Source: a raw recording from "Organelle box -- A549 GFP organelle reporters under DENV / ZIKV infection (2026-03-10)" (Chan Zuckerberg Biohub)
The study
Live A549 human lung adenocarcinoma cells, each well carrying one GFP-tagged organelle marker, were imaged in 3D every 6 h on a spinning-disk confocal in two uninfected wells, one Dengue-virus well and one Zika-virus well. The collection allows organelle markers to be compared across these conditions.

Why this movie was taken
It is one field from uninfected control well A4, one of 31 control fields with this marker (wells A4 and B4). Left panel: GFP-tagged SLC3A2, a plasma membrane marker, as the archive's maximum projection, which may not span the full cell depth; gamma 0.7, fixed contrast, brightest parts can saturate. Right panel: label-free phase of the same field, one plane. Scale 0.353 µm per pixel. There are only 4 frames, at 0, 6, 12 and 18 h after the first; filming began a few hours after virus was added to the infected wells. Cells can move, divide or detach unseen between frames. Bleaching, drift and focus are uncorrected. No channel reports infection, and the machine-predicted nucleus and membrane channels are not shown. Fields of one well may overlap and are not independent replicates. The field was not chosen for what it shows.

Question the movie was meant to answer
Without virus, what do cell number, shape and arrangement and the SLC3A2 signal look like over 18 h, as a baseline for the infected wells?

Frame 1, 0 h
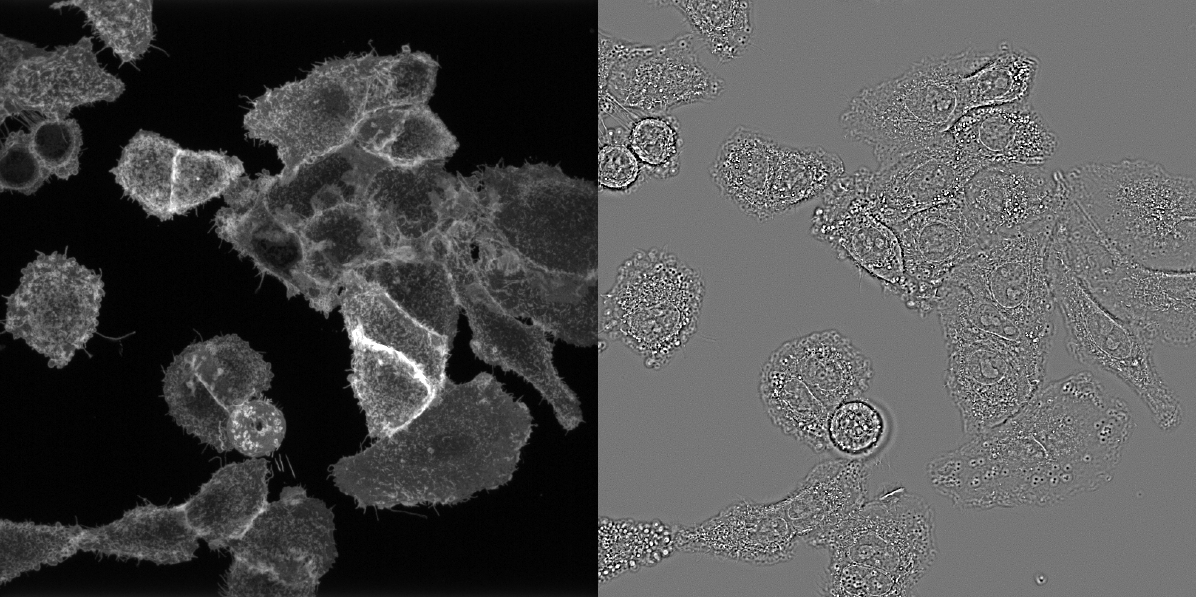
These A549 cells are lung adenocarcinoma cells that grow as a loose epithelium, crawling, pairing and dividing on the substrate. SLC3A2 (CD98hc) is a single-pass glycoprotein that escorts amino-acid transporters such as LAT1 to the plasma membrane and, in other work, binds integrin β tails, linking nutrient uptake to adhesion. Its GFP tag therefore outlines the cell surface. The experiment asks how these cells and this marker behave over 18 h without virus, as a baseline for Dengue and Zika wells.

The culture is sub-confluent: one cohesive island is surrounded by pairs and single cells with open substrate between them. Most cells are well spread, and fine SLC3A2-positive projections, probably microvilli and filopodia, stipple their surfaces and fringe their free edges. Contacts are brightest, most strikingly between two cells low in the island, partly because two membranes stand upright and add up in projection. Neighbours differ in overall signal, probably through unequal expression. One large, flat cell carries many round inclusions, perhaps vacuoles or lipid droplets.

A rounded, refractile cell beside a spread pair holds bright SLC3A2 clusters; it could be mitotic or detaching. Two adjoining round cells at the field's edge may be recent daughters, but a single frame cannot show that.

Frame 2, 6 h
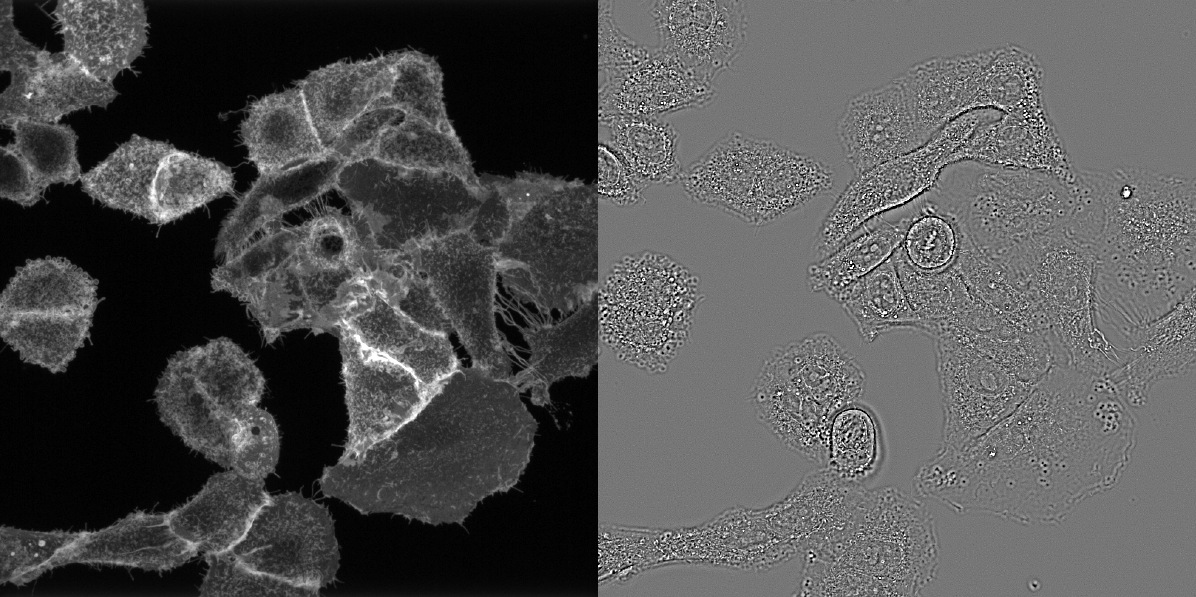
The uninfected cells are still growing and crawling, and now cover about 56% of the field, up from 51%. The lone cell at the far left, which had one nucleus, now has an SLC3A2-rich seam across it within a similar footprint, so it probably divided unseen and its daughters stayed attached. A straight new seam splits the island's top cell, and each half shows its own nuclear area where one nucleus lay before, so division is likely there too. Of the two round cells at the field's edge, one has flattened and shows an interphase nucleus, as expected of daughters respreading after mitosis.

Inside the island, one cell has rounded up and shows a dark-and-bright central bar in phase, probably chromosomes on a metaphase plate. SLC3A2 forms a ring around it, probably because the projection misses its top. Gaps crossed by fine membrane strands have opened nearby and at the island's right side, as expected when cells pull back while staying tethered by retraction fibres. The upper pair, which overlapped the island's edge at 0 h, has likewise pulled away and is held by a few strands.

The rounded cell beside the lower pair remains refractile, now oval with fewer bright clusters. If it stayed rounded throughout, normal mitosis is unlikely; stalled mitosis or poor attachment fits better. The large flat cell has spread by about a quarter, its inclusions still concentrated at its two ends. Contacts remain the brightest SLC3A2 sites.

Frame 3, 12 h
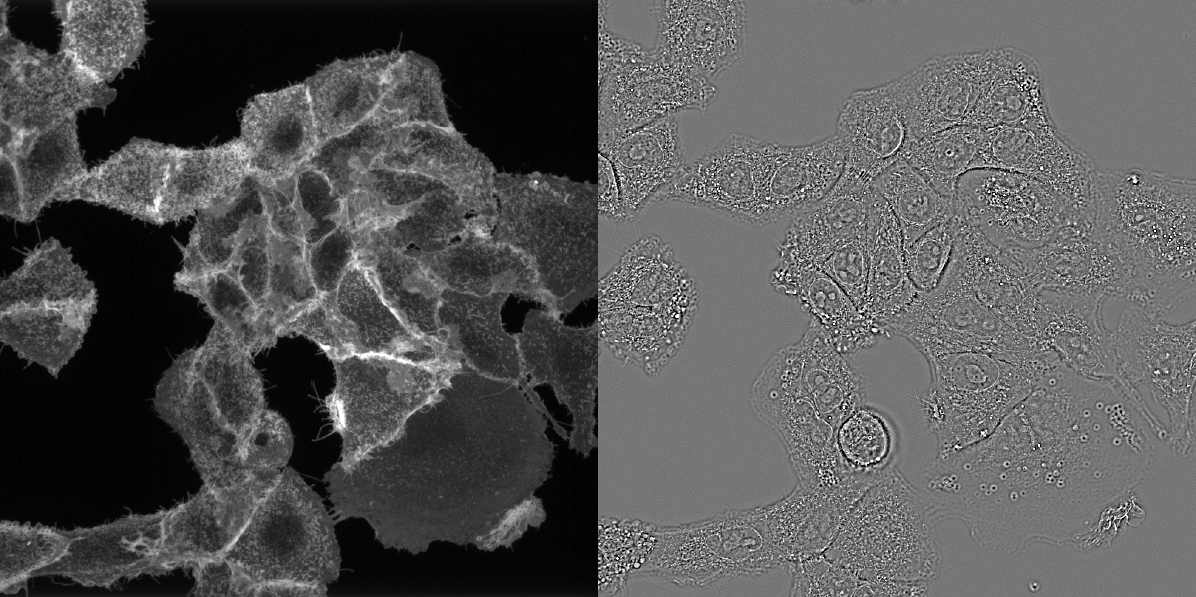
The separate groups are merging into one sheet as the uninfected cells spread and probably divide; they now cover about 64% of the field. The upper pair, tethered to the island only by strands at 6 h, has re-formed a broad overlapping contact with it and also bridges to the cells at the upper left, while the pair beneath has joined the island through a broad extension. The cells that probably arose from the lone far-left cell are still separate from the island, apart from fine filopodia reaching toward neighbours; phase now shows a nucleus on one side of their seam and probably another across it, supporting the earlier reading of division. The two former round cells at the edge have flattened further against a bright shared SLC3A2 seam, as daughters would.

Around the former mitotic cell, the strand-crossed gap has closed and several small cells with interphase nuclei are packed together. Two may be its daughters, but division fell between frames. New SLC3A2 borders outline these cells, and smooth patches probably mark overlapping lamellae. The island's right side is still incompletely sealed.

The lower triangular cell has gained a very bright tuft of long projections on its free edge, probably folded membrane with filopodia or retraction fibres. The round cell beside the lower pair remains rounded, further weakening normal mitosis. The large flat cell has spread again, to about 1.6 times its first area, with more inclusions scattered between the end clusters. The crumpled SLC3A2-rich pile at its rim resembles folded membrane on the edges of live cells in another uninfected field, so it is probably its own ruffled or retracted edge, though a cell fragment is possible.

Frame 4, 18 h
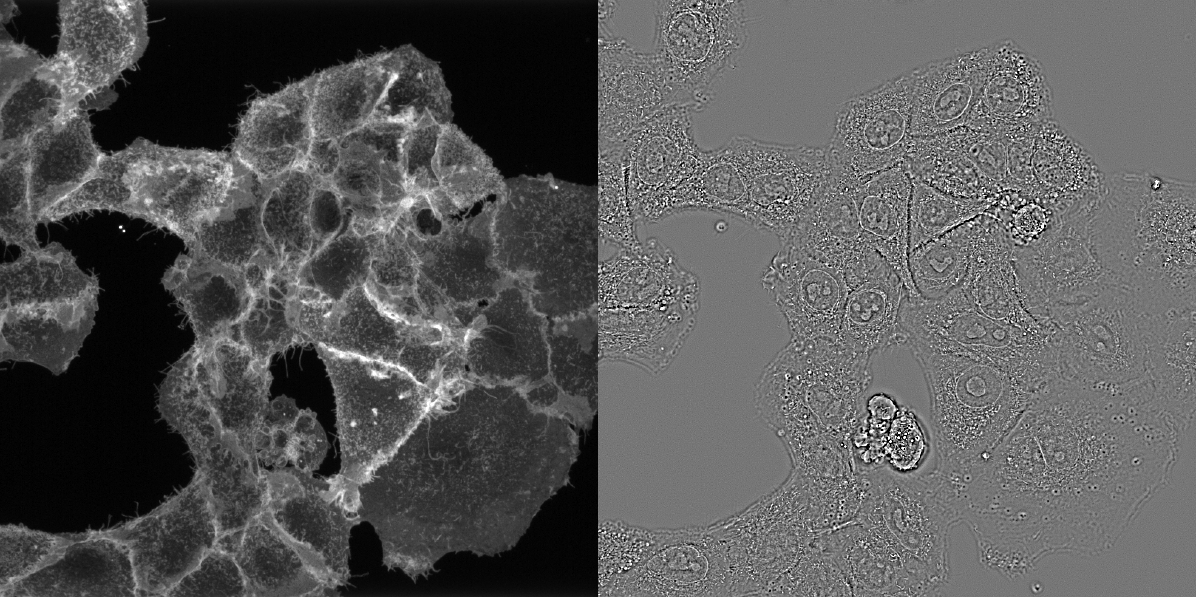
The culture has closed further into a sheet, now covering about 68% of the field, while one cell dies, so turnover accompanies growth even without virus. The persistently rounded cell has broken into refractile lobes, with SLC3A2 outlining many round blebs. This looks like apoptosis, perhaps after failed mitosis, and makes normal division very unlikely. A new rounded, granular body at the island's upper right may be another dying cell; its dark centre in SLC3A2 is also what a cell rounded beyond the projection would show, so mitosis is not excluded.

The triangular cell has lost its tuft; its free edge is now smooth and taut, and bright SLC3A2 clumps lie over its body, possibly folded membrane carried inward or internalised. Broad SLC3A2-rich membrane now joins its lower corner to the lower group where only fine strands bridged before, and the enclosed gap has shrunk to less than half its area. The island's right side has mostly sealed along SLC3A2-rich seams, and the lower group has more borders, from division or arrivals. The far-left daughters have now also met the upper-left cells.

The large flat cell remains spread and its rim pile is gone. Phase suggests two nuclei pressed together along a thin line, without an SLC3A2 seam between them, so it may be binucleate. A similar line was already present at 0 h, so it probably did not arise during the movie. SLC3A2 still concentrates at contacts.

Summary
These uninfected A549 cells behave as a loose epithelium: they spread, crawl, attach to neighbours and add cells. SLC3A2 marks their surface, where in other work it supports amino-acid transport and integrin signalling (PMC6242995). At 0 h, an island, pairs and single cells were separated by open substrate. By 6 h the lone far-left cell and the island's top cell each carried a new SLC3A2 seam, probably after division, one of two round edge cells had respread, and an island cell had rounded with a metaphase-like bar. Strand-crossed gaps opened in the island, and the upper pair pulled back from its edge, as cells moved apart while staying tethered. By 12 h small interphase cells filled the mitotic region, and the upper and lower pairs were broadly joined to the island. By 18 h most internal gaps had closed, the far-left daughters had met the upper-left cells, and the groups formed a connected sheet around remaining open areas. The large flat cell kept spreading throughout. One rounded cell, seen in nearly the same place from 0 to 12 h, had become blebbed and probably apoptotic by 18 h. SLC3A2 stayed strongest at many contacts.

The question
The movie answers this partly. All four frames show the uninfected baseline: cells gain neighbours, spread and merge, raising the covered area from about 51% to 56, 64 and 68% of the field. Three other uninfected fields, two from the other well, also gained cover (by about half to three quarters over 18 h, against a third here). Cell number appears to rise, supported by the 6 h seams, the respreading edge pair, the metaphase-like cell and the denser packing at 12 and 18 h, but cells cross the field edges and no division was caught completing. SLC3A2 keeps outlining surfaces, projections and contacts, and varies widely between neighbours. Total signal rises by about half, mostly because cells cover more area; signal per covered area rises about 15% here but changes by only about −6 to +4% in the other three control fields, so the baseline per area is roughly steady. Only about 0.1% of the image is near saturation; overlap in projection and uncorrected bleaching still prevent reading this small rise as more SLC3A2 per cell. The 18 h frame shows that rounding, blebbing and probable death occur without virus, so these features alone cannot indicate infection. One field cannot give their rates or a comparison with infected wells.

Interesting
1. The persistently rounded cell beside the lower pair (0–12 h) became a blebbed cluster at 18 h. It may have stalled in mitosis and then died; poor attachment is an alternative. Death is likely, the cause uncertain, and continuous identity is assumed. Imaging every few minutes with a DNA label and caspase reporter would test this.

2. The large flat cell spread from about 2,000 to 3,300 µm² and appears to hold two nuclei at 18 h, pressed along a line like one already seen at 0 h. Its inclusions, concentrated at its ends early, later became more scattered. It could be a polyploid or senescent cell. Spreading is clear; the rest is tentative. DNA content, senescence markers, and lipid and lysosome dyes would help.

3. The triangular cell's SLC3A2-rich tuft at 12 h was gone by 18 h, when its edge was smooth and bright clumps lay over its body. The flat cell's crumpled rim pile came and went over the same frames, and live cells in another uninfected field carry similar folds, so such folding is probably part of normal edge movement. Whether the triangular cell's clumps came from its tuft, by inward folding or endocytosis, is uncertain. Faster 3D imaging with surface-labelled SLC3A2 and endosome markers would separate these.

